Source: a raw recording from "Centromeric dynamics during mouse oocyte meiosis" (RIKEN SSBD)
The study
The collection contains confocal time-lapses of mouse oocytes, made to study SUMO, PIAS ligases, Sgo2 and PP2A at centromeres, and centromeric cohesion, during meiosis.

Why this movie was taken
It is one of several similar recordings of oocytes expressing Sgo2-SunTag, to follow this protein over time in a living oocyte. No drug or other treatment is mentioned. Left: fluorescence, with Sgo2-SunTag in green and H2B-mCherry (chromosomes) in magenta. Right: transmitted light, middle plane only. There are 141 frames about 2.1 min apart, 0 to 293.9 min; the meiotic stage at time 0 is not recorded. Field 30 µm, 0.085 µm per pixel. Fluorescence is a maximum projection of 10 planes 2.5 µm apart, so depth is lost and objects may overlap. Images are smoothed (gamma 0.8), with contrast fixed per channel; a weak channel can show mostly background. Bleaching is uncorrected, so dimming alone does not show protein loss. Whole-field jumps are probably microscope re-centring.
Question the movie was meant to answer (inferred): where is Sgo2-SunTag relative to the chromosomes, and do its distribution and the chromosome arrangement change over time?

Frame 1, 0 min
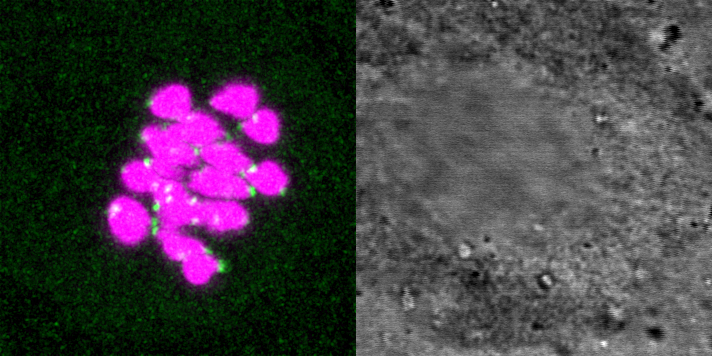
This mouse oocyte is in meiosis with fully condensed chromosomes that have not formed a compact plate, most likely prometaphase I, although the stage was not recorded. H2B-mCherry shows separate or overlapping ovoid bodies, many 3-4 µm across, in a cluster about 15-17 µm wide. Their bulk fits bivalents, the paired homologues of meiosis I, but the projection prevents a count against the 20 expected. The transmitted-light plane shows a smooth, granule-poor zone around the cluster, probably the forming spindle or the former nuclear area, since either can exclude organelles; microtubules are unlabelled.

In other work, Sgo2 recruits the phosphatase PP2A to centromeres, where it keeps the cohesin subunit Rec8 dephosphorylated and so resistant to separase. Arm cohesin can then be cut at anaphase I to part homologues, while centromeric cohesin holds sister chromatids together until meiosis II.

Sgo2-SunTag already sits in small foci, some closely spaced, mostly at chromosome edges and tips. That fits centromeres, because mouse chromosomes are telocentric, though no centromere marker confirms it. Foci lying over chromatin may be centromeres seen end-on or overlapped in depth. The recording can now test whether these foci persist, move or fade as the chromosomes rearrange.

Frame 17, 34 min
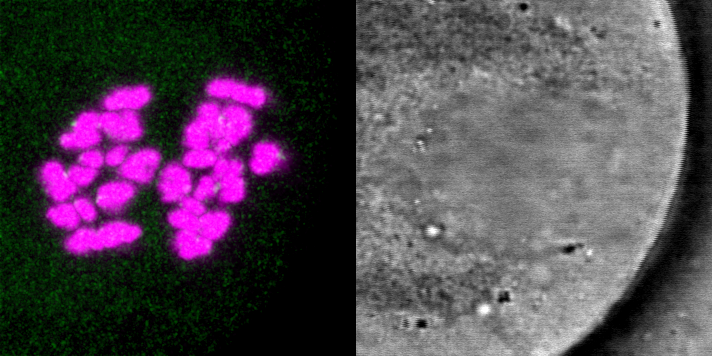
The oocyte has entered anaphase I. The bivalents first drew into a plate about 9 µm thick by 27 min, down from 12-13 µm, with Sgo2-SunTag foci on both faces, as expected if homologous centromeres were pulled toward opposite poles. The plate still held at 29 min. At 31 min it resolved into smaller bodies that fit dyads, and by 34 min these formed two sets about 10 µm apart. Separase presumably cut arm cohesin, freeing the homologues. The smooth zone was streaked along the separation axis before the split, so it now looks like the spindle. Cortex appears within about 4 µm of one set, consistent with the spindle moving toward it before polar body extrusion.

Sgo2-SunTag foci were as bright at 21 min as at 0 min, then weakened. Many were still on the chromosomes at 31 min, at about two-thirds of their earlier contrast, and fewer than half can be found at 34 min. A steady signal that then drops within minutes suggests release or degradation more than bleaching, though defocus may contribute. In this oocyte, therefore, some Sgo2 outlasts the start of homologue separation. That would suit protection while separase is active, but REC8 is not imaged.

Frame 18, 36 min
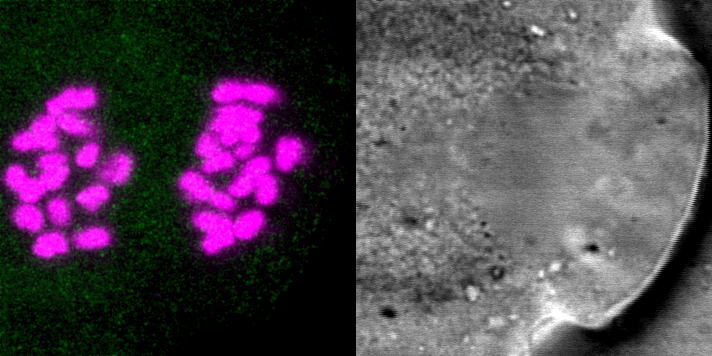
The oocyte is driving its homologue sets apart while the cortex begins to form the first polar body. The sets move from about 10 to 14-15 µm apart in one 2.1-min interval, so anaphase I is still fast. Shortening of kinetochore fibres and spindle elongation could both contribute, but unlabelled microtubules leave this open. The smooth zone between the sets fits the spindle midzone.

Over the outer set, the evenly curved cortex now bulges outward from a base roughly 25 µm wide, with a sharp shoulder on each side. Probably an actomyosin ring is starting to constrict there, as in other mouse oocytes, where signals from chromatin and spindle position it. The outermost chromosomes stay about 4 µm from the membrane, so chromosomes and bulge advance together.

Distinct Sgo2-SunTag foci are no longer evident on either set, extending the earlier loss. The remaining diffuse signal cannot distinguish dispersed Sgo2 from free SunTag-binding fluorescent reporter.

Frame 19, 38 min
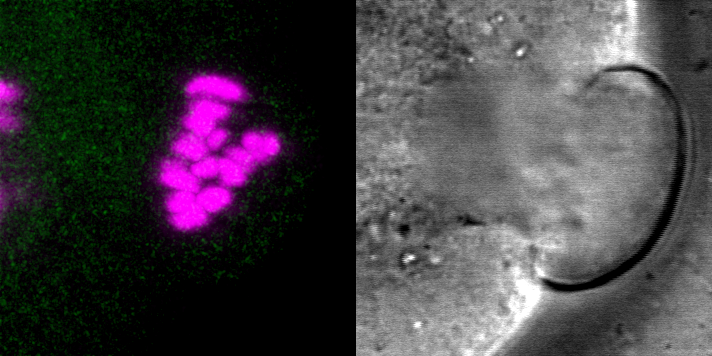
The oocyte is now cleaving off its first polar body while the spindle continues to elongate. The base of the bulge has narrowed from roughly 25 to 15 µm in 2.1 min, turning a shallow dome into a rounded cap wider than its neck. That suggests the presumed actomyosin ring is contracting quickly, with the displaced cytoplasm inflating the bulge.

The gap between facing edges of the homologue sets has widened from about 4 to 12 µm at its narrowest. The inner set is now mostly outside the field, so the full separation cannot be measured. Such a large gain probably reflects spindle elongation as well as poleward movement. The outer set remains about 4 µm from the membrane and is packed slightly tighter, its trailing chromosomes level with the neck, so it has yet to clear the furrow. Smooth cytoplasm still runs through the neck, presumably midzone keeping the passage open.

The outer chromosomes still lack Sgo2-SunTag foci, so no reloading is detectable.

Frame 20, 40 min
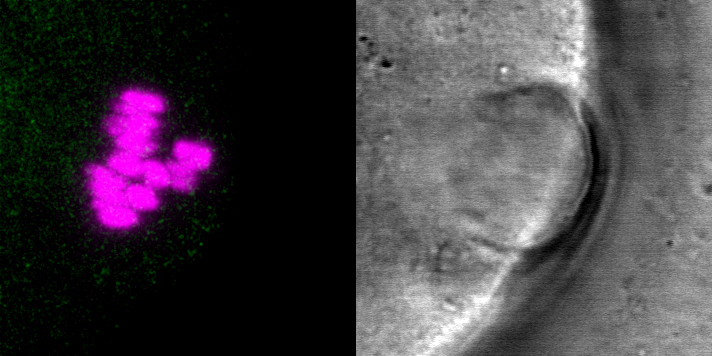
The oocyte is still cleaving around its outer homologue set, and the furrow appears to cut inward along both flanks of the bulge. Indented cortex runs beside the set, leaving roughly 11-12 µm between the visible ends. The bulge's outline is about 14 µm wide, against 19 µm two minutes earlier, and its tip now projects only slightly beyond the flanking cortex. Furrow contraction and cortical tension could shrink the bulge, perhaps with the zona pressing it back. However, the field also jumps by about 6 µm, and only one plane is seen, so a different section through the bulge explains the change at least as well. It is not evidence that the polar body is rounding up.

The outer homologue set comes within about 2 µm of the bulge's membrane, mostly because the membrane lies closer to it. Its dyads overlap more, suggesting modest packing or rotation. The trailing ones still lie near the furrow ends, so abscission is not shown. The inner set has left the field, probably through re-centring, so spindle elongation can no longer be measured.

No Sgo2-SunTag foci have returned on the visible set.

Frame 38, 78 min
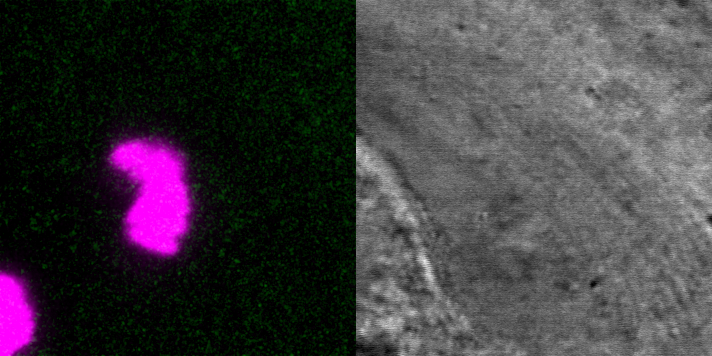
The oocyte has passed from anaphase into telophase I, with one homologue set on each side of a membrane boundary that becomes clear at about 59-61 min. A second H2B-mCherry mass, presumably the inner set, is back in view about 9 µm away, on the granular side. Cytokinesis looks well advanced, though one plane cannot show abscission.

The tracked dyads, still distinguishable at 46 min, merge by about 59 min into a smooth mass that shortens from roughly 13 to 10 µm and hooks toward the division plane. Chromosome clustering, as at mitotic exit, probably drives this. Mouse oocytes normally enter meiosis II without rebuilding nuclei, and none is evident here.

The outer compartment keeps growing instead of rounding up small. Its outline widens from about 15 to over 20 µm by 44 min, and its far cortex recedes from the chromosomes, from about 2 to 14 µm by 59 min, then leaves the field. Cytoplasm probably flowed in, making an unusually large polar body, although flattening or tilt could contribute. The tracked set stays in view throughout, so it is the one that moved out with the bulge.

Neither mass shows Sgo2-SunTag foci.

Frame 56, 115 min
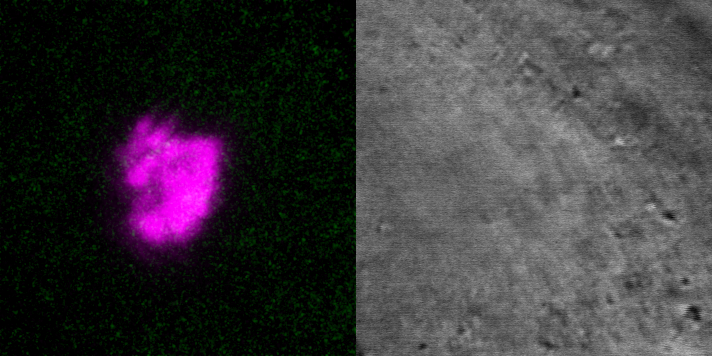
The oocyte appears to be moving from meiosis I exit into meiosis II: its clustered dyads stay packed in a kidney-shaped mass until about 103 min, then loosen. By 115 min the mass has widened from about 6 to 9 µm, and short rods separate at one end. Rising CDK1 activity and a reassembling spindle probably spread the chromosomes for prometaphase II. Rotation may also widen the projection, and dimmer, less saturated H2B-mCherry may reveal hidden gaps, but still-condensed rods argue against nuclear re-formation.

The compartment around this set extends about 30 µm from the boundary, and a dark gap, probably perivitelline space, shows beyond that boundary from about 82 min. Such a size would suit an oocyte, yet these chromosomes have been followed without a break since anaphase, and they are the set that moved into the bulging cortex. The first division was therefore probably much more equal than usual, leaving an outsized polar body. In other work, untreated mouse oocytes made a tiny first polar body and never two cells of similar size (PMC3256179).

A few faint Sgo2-SunTag specks now lie over the loosened chromosomes. They could be early centromeric reloading, but are too near background to claim.

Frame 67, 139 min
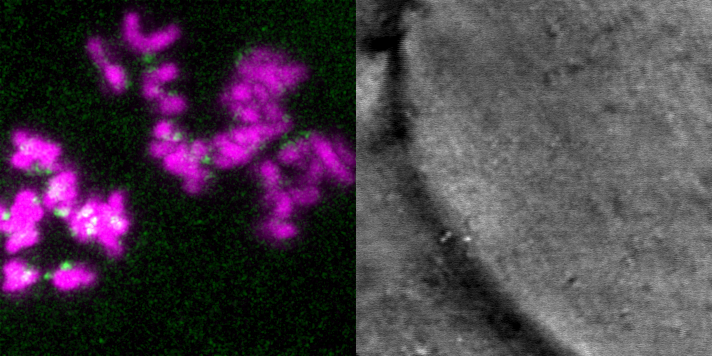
The tracked chromosome set is coming apart into individual condensed chromosomes, supporting entry into a prometaphase II-like state. It spreads from about 9 to 16 µm by 124 min and at least 23 µm by 139 min, with rods and a V-shaped body that fit dyads. Renewed microtubule forces and loss of the glue that clustered them could do this, but such scatter, with no plate, suggests spindle forces are not yet organised.

Sgo2-SunTag foci become convincing from about 130 min, mostly near chromosome edges and tips. Their return despite continued imaging argues that bleaching alone did not erase them at anaphase. Renewed centromeric loading is likely: in other work, most Sgo2 leaves pericentromeric chromatin at meiosis I exit and is recruited again as oocytes progress into metaphase II (PMC12436617).

A second set enters view from about 128-130 min, mostly beyond a dark intercellular cleft. It lies on the side where the inner homologue set was last seen at 80 min, so it is most likely the sister set, although it was out of view between. Its compact chromosomes carry brighter foci, but its H2B-mCherry is brighter in similar proportion. Depth and overlap could therefore explain much of the difference, and it does not yet show unequal Sgo2.

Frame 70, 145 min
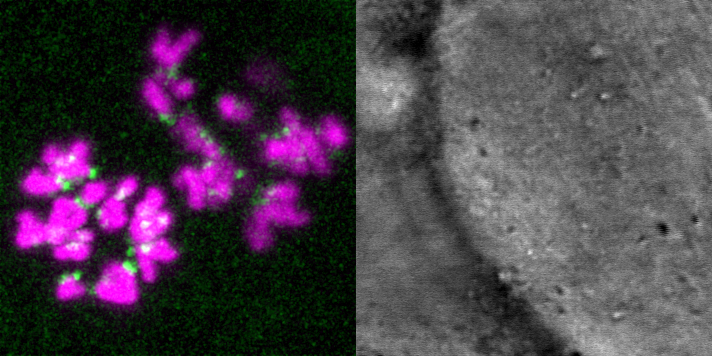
Both chromosome sets are still rearranging without forming a plate, as in early prometaphase. The brighter set, now wholly in view, spreads loosely across about 13-14 µm around small chromatin-free gaps. Many of its Sgo2-SunTag foci sit on inward-facing edges, clearest at 143-145 min. If these are centromeres, kinetochores may be engaging a central mass of microtubules while arms point outward, like the prometaphase belt known from mouse meiosis I. Paired foci at one end of a small body could be sister centromeres, but overlap prevents certainty.

The dimmer set narrows from at least 23 to about 17 µm, and its foci show on several clusters. Microtubules may be gathering it, although rotation could contribute and one chromosome fades, probably leaving the imaged depth.

The brighter set overlaps the cleft in projection. Its plump 3-4 µm bodies are probably clustered dyads of the sister set, as its position suggests, though bulk alone would also fit a neighbour's bivalents.

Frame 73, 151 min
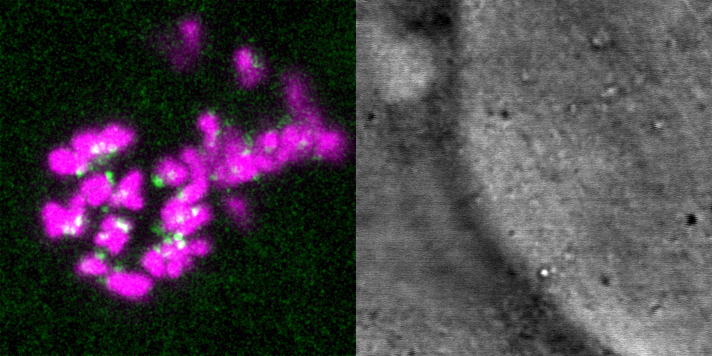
The dimmer chromosome set is gathering after its scatter, but it does not yet show a plate. Most of its separate clusters converge by 149 min into a band that, at 151 min, is about 14 µm long and 4 µm thick. Microtubule attachments and chromosome-arm motors may be drawing the chromosomes in. Rotation of the set toward an edge-on view could narrow it too, and a band seen for only two frames may not last. At least two chromosomes remain several micrometres outside it, one of them faint as if leaving the imaged depth, so alignment is incomplete at best. Weak Sgo2-SunTag foci persist along the band without forming two clear rows.

The brighter set keeps its 14 µm spread and opens into a ring-like arrangement with a few chromosomes inside. Several stronger foci, including those on the side facing the band, still point inward, modestly supporting the central-microtubule idea.

The sets now meet in projection, yet the brighter one straddles the cleft seen in the middle plane. It probably lies at another depth, so contact does not show a shared cell.

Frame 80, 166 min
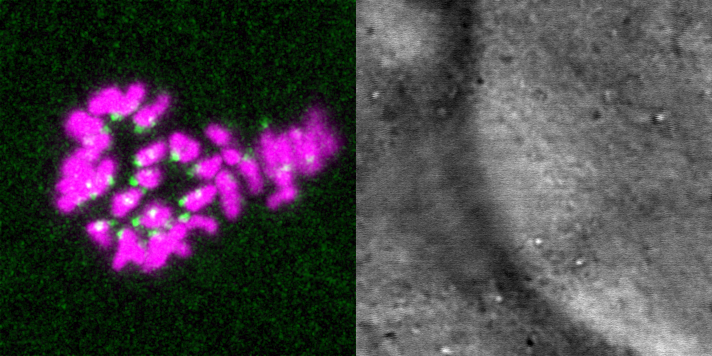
The brighter set is still in a prometaphase-like ring, but its chromosomes increasingly show where their Sgo2-SunTag sits. It keeps its 14-16 µm spread, and from about 160 min separate ovoid rods, 2-3 µm long, line the chromatin-free centre. Several carry a strong focus or close pair at only one end, often facing that centre, as expected if telocentric centromeres are drawn toward central microtubules while arms trail outward. A bivalent should usually have centromeres at opposite ends, so this favours dyads and a sister set over a neighbour's meiosis I chromosomes, although overlap could hide second foci.

The dimmer set's thin band did not last: it broadened into clumps by 153-160 min, and by 166 min a clump about 7-8 µm across remains. The outliers have rejoined or left the imaged depth, and slender rods between the sets cannot be assigned. Its Sgo2-SunTag foci remain weaker, and neither set has formed a stable plate.

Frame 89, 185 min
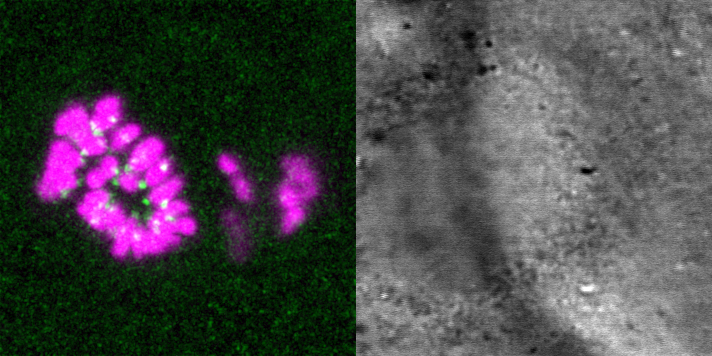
The brighter set remains in a prometaphase-like arrangement, its chromosomes drawn slightly closer without forming a plate. They shuffle around gaps that repeatedly change shape, and by 185 min most lie edge to edge, spanning about 14 µm around a chromatin-free centre of roughly 3 µm. Several Sgo2-SunTag foci still line that centre on inward-facing tips. If these are centromeres, microtubules are probably holding them inside while arms splay outward. Their persistence suggests that Sgo2 remains loaded, with no loss like that at anaphase I, although unlabelled cohesin leaves protection untested.

The slender rods between the sets separate from the brighter one by about 172 min and stay apart. Their weaker Sgo2-SunTag and fading H2B-mCherry resemble the dimmer set, so they more likely belong there. That set's remaining clump narrows from 7-8 to about 4 µm wide. Its foci are barely detectable by 185 min, but chromatin fades too, so movement out of the imaged depth is likelier than chromosome compaction or selective Sgo2 loss.

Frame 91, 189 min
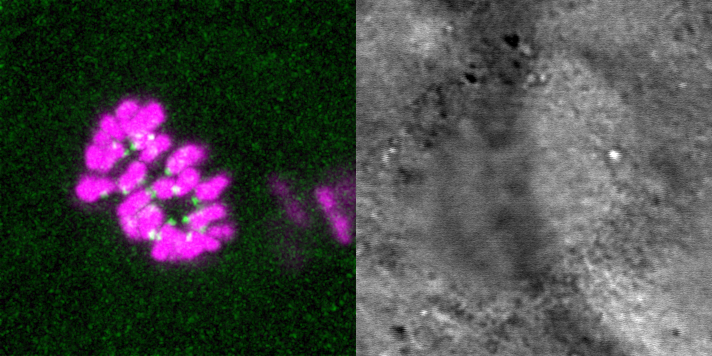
The brighter set remains in a prometaphase-like arrangement, with chromosomes still turning and sliding past one another but no plate forming. Its overall spread stays near 14 µm, while a loose group of chromosomes now surrounds a small gap beside the main ring. Around the ring's 3 µm centre, several rods lie roughly radially at 189 min, with Sgo2-SunTag foci at their inner tips and arms pointing outward. Microtubules probably hold the presumed centromeres inward while chromosomes keep adjusting their attachments. The foci remain sharp as their chromosomes move, so Sgo2 appears stably loaded, with no loss like that at anaphase I.

The dimmer set shows little H2B-mCherry and no clear Sgo2-SunTag foci by 189 min. Because all the structures shift together and part of this set leaves the field, re-centring, perhaps with a change in depth, explains this better than Sgo2 release.

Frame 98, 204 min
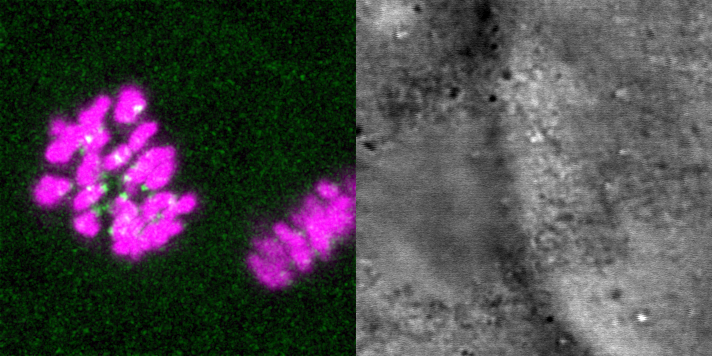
The two chromosome sets now look organised differently. The dimmer set returns to view by 197 min, already as rods packed side by side across a band about 5 µm thick, with at least 11 µm visible. An edge-on metaphase II-like plate would fit, but the 151-min band proved transient and this one is cut by the field edge.

The brighter set stays prometaphase-like, spread over about 14-15 µm. Its 3 µm ring loses shape as rods slide and some lie parallel. By 204 min, foci instead gather around a small gap between clusters. Presumed centromeres still tend to face inward, so microtubules are probably regrouping them. This set mostly overlies the granule-poor zone beside the cleft, supporting a spindle there.

Sgo2-SunTag foci stay sharp on the brighter set. On the band they are reduced to weak specks, denser than background but only about 60% as bright as on this set at 145-178 min, although its H2B-mCherry has recovered. Some Sgo2 may have left these centromeres. The band's chromatin is also blurrier than before, however, and blur hides small foci more than whole chromosomes. Bleaching is less likely, because the brighter set holds its foci in the same field.

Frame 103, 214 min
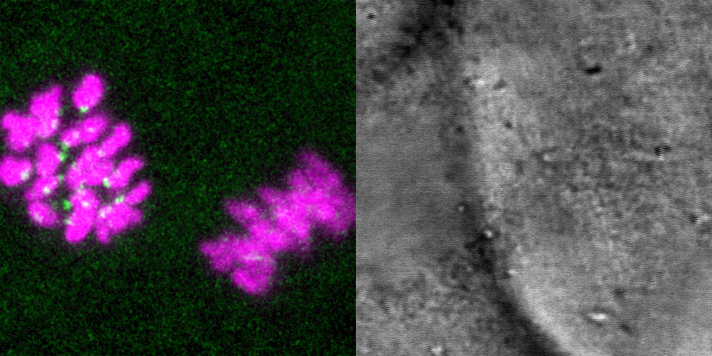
The brighter set is still prometaphase-like, with chromosomes that keep rocking while most presumed centromeres face inward. The uppermost ovoid carried its Sgo2-SunTag focus at its inner tip at 202 min, shows it on its side at 204-208 min, and has it mainly at the inner tip again at 210-214 min. Changing pulls from central microtubules could rock a chromosome this way, but so could passive tumbling or rotation in depth, so it does not show a steady inward pull. Across the whole set, about three-quarters of the foci lie in the inner half of the chromatin, which fits centromeres held inside with arms outward. A gap lined by foci opens near the opposite edge at 208-210 min and partly closes by 214 min. The set still spans about 14 µm with no plate, so its chromosomes keep sliding without a lasting common alignment. The foci stay sharp, giving no sign of Sgo2 release.

The dimmer set's band has now lasted about 17 min. At least 13 µm is visible, and short arms project from both sides, broadening it to 6-7 µm. A plate seen edge-on, with centromeres central and arms trailing outward, remains plausible. Weak Sgo2-SunTag specks persist on it, with a faint streak inside one end at 212-214 min, so some Sgo2 probably remains.

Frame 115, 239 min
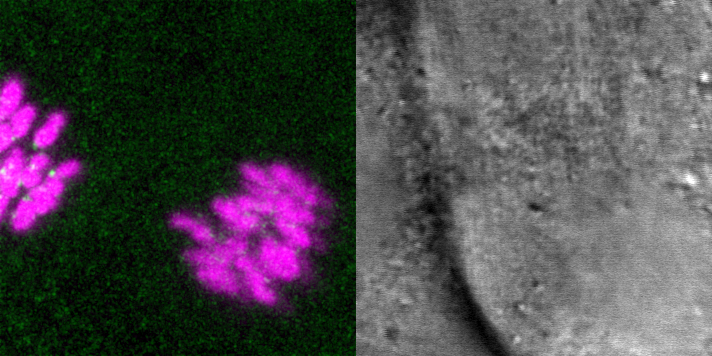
The dimmer set has opened from a band into a rosette, more likely a plate turning toward face-on view than chromosomes losing alignment. Rods first stood side by side across the band at 218 min, then by 235-239 min formed a body about 12 µm across with small chromatin-free gaps. Its breadth stays close to the band's earlier length, as tilting predicts, and granule-poor cytoplasm around it fits a spindle. Still, real scattering is possible, and one rod juts out throughout from 218 min, so alignment is at best incomplete.

Faint Sgo2-SunTag specks still lie on this set, so low levels probably remain at its centromeres.

The brighter set partly leaves the field. Its visible rods lie increasingly parallel from 227 to 235 min, several with foci at inner tips, consistent with presumed centromeres pulled inward. Those foci persist, with no sign of anaphase II. The gap between the sets widens from about 5.5 to 8.5 µm, supporting separate compartments.

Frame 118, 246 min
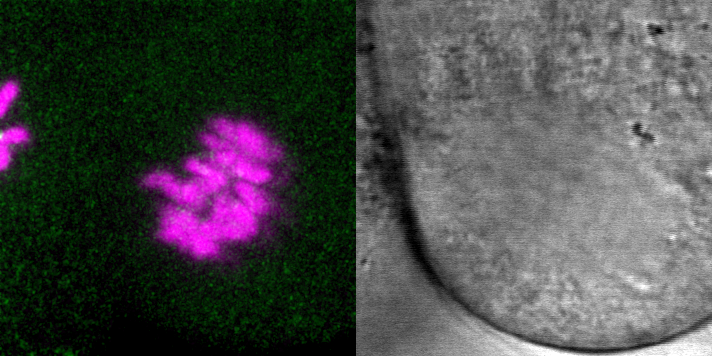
The dimmer set is holding a loosely ordered, metaphase II-like arrangement while its chromosomes still adjust. It stays a rosette about 12 µm across, with no anaphase II separation. One rod at its lower edge folds in by 244 min, leaving a smooth arc. The persistent outlier still juts out, but its inner end now joins its neighbours, perhaps through continuing congression. This fits a tilted plate, though the gaps still shift and alignment remains unproven.

Its compartment is now clearer: a continuous rounded cortex lies about 7-8 µm beyond the set, which sits in granule-poor cytoplasm, consistent with a spindle. The cleft now falls between the two sets, strengthening the case for separate cells. The visible curve has a radius near 17 µm, tight for a whole mouse oocyte but large for a typical polar body. That suits the outer product of an unusually equal first division, because this is the set that moved out with the bulging cortex.

Sgo2-SunTag specks on this set sink close to background, too weak to call a loss. A focus remains at the visible edge of the brighter set, which is mostly outside the field.

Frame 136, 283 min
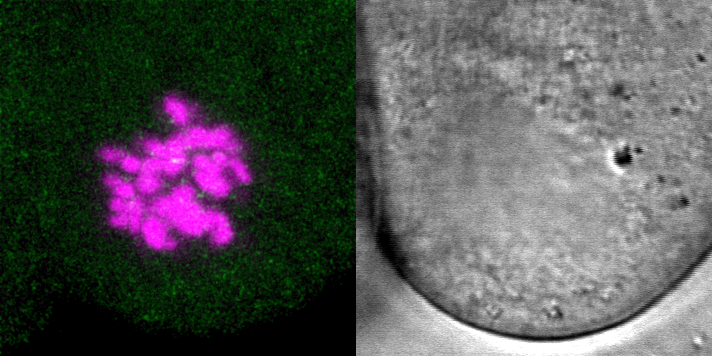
The dimmer set remains in a prometaphase II-like or loosely ordered metaphase state, still adjusting its chromosomes without starting anaphase II. It expands only from about 12 to 13 µm, but by 265-271 min its rods stand apart and many point outward around irregular gaps. Microtubules presumably hold the centromeric ends while arms splay out, though a more face-on view could also reveal the rods. A cleft between upper and lower groups at 265-277 min changes shape instead of widening steadily, arguing against sister separation.

The fold-in I described at 246 min did not last: a lower rod juts out again by 265-271 min, and the long-standing outlier never fully joins. By 283 min another rod projects from the opposite edge, so alignment is still incomplete.

A few weak Sgo2-SunTag foci reappear at inner tips and gap edges, clearest at 271-277 min. Some Sgo2 is therefore still retained, probably at centromeres. The brighter set has left the field, ending direct comparison.

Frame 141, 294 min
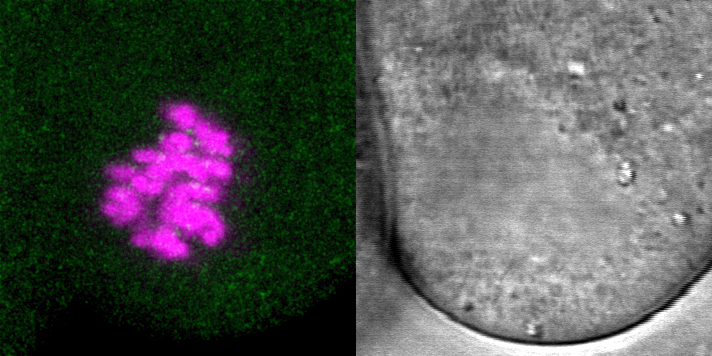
The dimmer set ends the recording still adjusting its chromosomes in a prometaphase II-like or loosely ordered metaphase state, with no anaphase II. It narrows from about 13 to 11 µm while its length stays near 13 µm. The long-standing outlier meets its neighbours from 290 min and lies against the upper group by 294 min, perhaps through late congression. Its earlier contact at 246 min did not last, however, and turning of the set could also produce the narrowing. A lower rod swings outward at 290 min and curls back by 294 min, so microtubules or passive tumbling still move individual chromosomes.

Weak Sgo2-SunTag foci persist to the end along gaps and near the outlier's inner end, fitting retention at inward-facing centromeres. Mouse oocytes normally arrest at metaphase II until fertilisation. This set lies in the outgrown compartment, probably an outsized polar body that inherited enough cytoplasm to behave like the oocyte, so the absence of sister separation may reflect the same arrest. Without REC8 imaging, retained Sgo2 does not prove active cohesin protection.

